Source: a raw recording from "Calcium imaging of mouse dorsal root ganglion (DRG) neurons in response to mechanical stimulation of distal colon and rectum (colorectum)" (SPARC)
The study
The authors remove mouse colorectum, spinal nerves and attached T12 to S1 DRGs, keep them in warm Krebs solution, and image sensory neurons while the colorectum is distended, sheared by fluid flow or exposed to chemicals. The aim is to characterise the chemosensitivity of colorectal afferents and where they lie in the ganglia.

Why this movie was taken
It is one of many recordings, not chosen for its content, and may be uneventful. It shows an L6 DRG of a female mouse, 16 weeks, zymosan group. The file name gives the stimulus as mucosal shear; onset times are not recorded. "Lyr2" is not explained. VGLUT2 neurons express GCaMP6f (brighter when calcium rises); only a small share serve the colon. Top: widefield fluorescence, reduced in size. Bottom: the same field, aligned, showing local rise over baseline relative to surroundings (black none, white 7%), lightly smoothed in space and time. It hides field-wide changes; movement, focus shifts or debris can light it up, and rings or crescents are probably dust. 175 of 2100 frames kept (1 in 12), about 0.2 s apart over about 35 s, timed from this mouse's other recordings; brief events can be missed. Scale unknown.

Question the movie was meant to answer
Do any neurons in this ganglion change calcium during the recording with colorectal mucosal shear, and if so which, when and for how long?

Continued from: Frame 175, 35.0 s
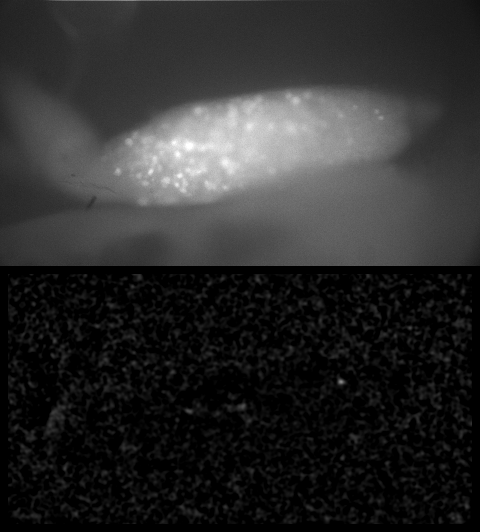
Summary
Colorectal sensory neurons turn mucosal force into spikes. When these reach the soma in the ganglion, calcium enters and GCaMP6f brightens until pumps and stores clear it. Here a few small somata at the tapered end very probably did this, while the dense cluster by the trunk showed no convincing response. The tip neuron was already raised at 0.0 s and cleared within about a second. At 5.6 s the ganglion was pulled slightly out of place, where it stayed until 27.8 s, and about seven somata rose within half a second. Most cleared by about 9.5 s. The row neuron lasted to about 16 s, with brief returns near 17.7 and 20.5 s. The tip neuron fired in bouts until about 27.6 s. The upper-margin neuron rose from about 8 s, strengthened after 20.5 s and cleared by 29.4 s. A soma deeper than it rose from about 19 to 20 s and stayed raised to the end.

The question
Yes, very probably. The best cases are the tip neuron (0.0 s; 5.4 to 11 s; 12 to 16.5 s; peak at 21.7 s; short bouts to 27.6 s), the row neuron (5.6 to about 21 s, in bouts after 16 s) and the upper-margin neuron (8 to 29 s). The tip partner, the deeper pair and the left-hand row cell are likely brief responders (about 5.6 to 9 s). The late deeper soma is uncertain, since it outlasts the others and partly follows tissue position. Shear times are not recorded, but the displacement probably marks them: in this ganglion's other shear recording the same tip, row, deep and upper-margin somata rise as a similar shift, also of about 22 s, begins, and in a distension recording the tip neuron rises and clears with each of four steps. Their signals do not scale with the size of the shift, so calcium explains them better than focus. That makes them probable colorectal afferents, possibly of the class driven by both flow and stretch that is reported in L6 [PMC6513768].

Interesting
1. The tip neuron repeatedly loaded and emptied, and was raised before the displacement. The early event was probably spontaneous; the later bouts could be intermittent drive from an adapting ending. I am confident of the bouts to 22 s and fairly confident of the weaker ones after. Long no-flow recordings, then nerve block, would separate somatic from peripheral origin.

2. Afferents adapted differently under one stimulus: some fell silent within about three seconds, others fired for over twenty, and the upper-margin neuron began about two seconds late. This may reflect endings at different sites or in different layers of the colon wall. Confidence is moderate, because movement and the display ceiling blur early amplitudes. Timed flow with a calcium-insensitive reference fluorophore would test it.

3. Responders lay close together at the tapered end, and touching tip cells rose together but later diverged. This could reflect shared targets or, since colitis increases satellite-glia coupling [PMC4602093], local coupling. Confidence is low, since small changes in bright or deep cells are harder to detect. Colonic retrograde tracing, gap-junction blockers and comparison with uninflamed mice would help.

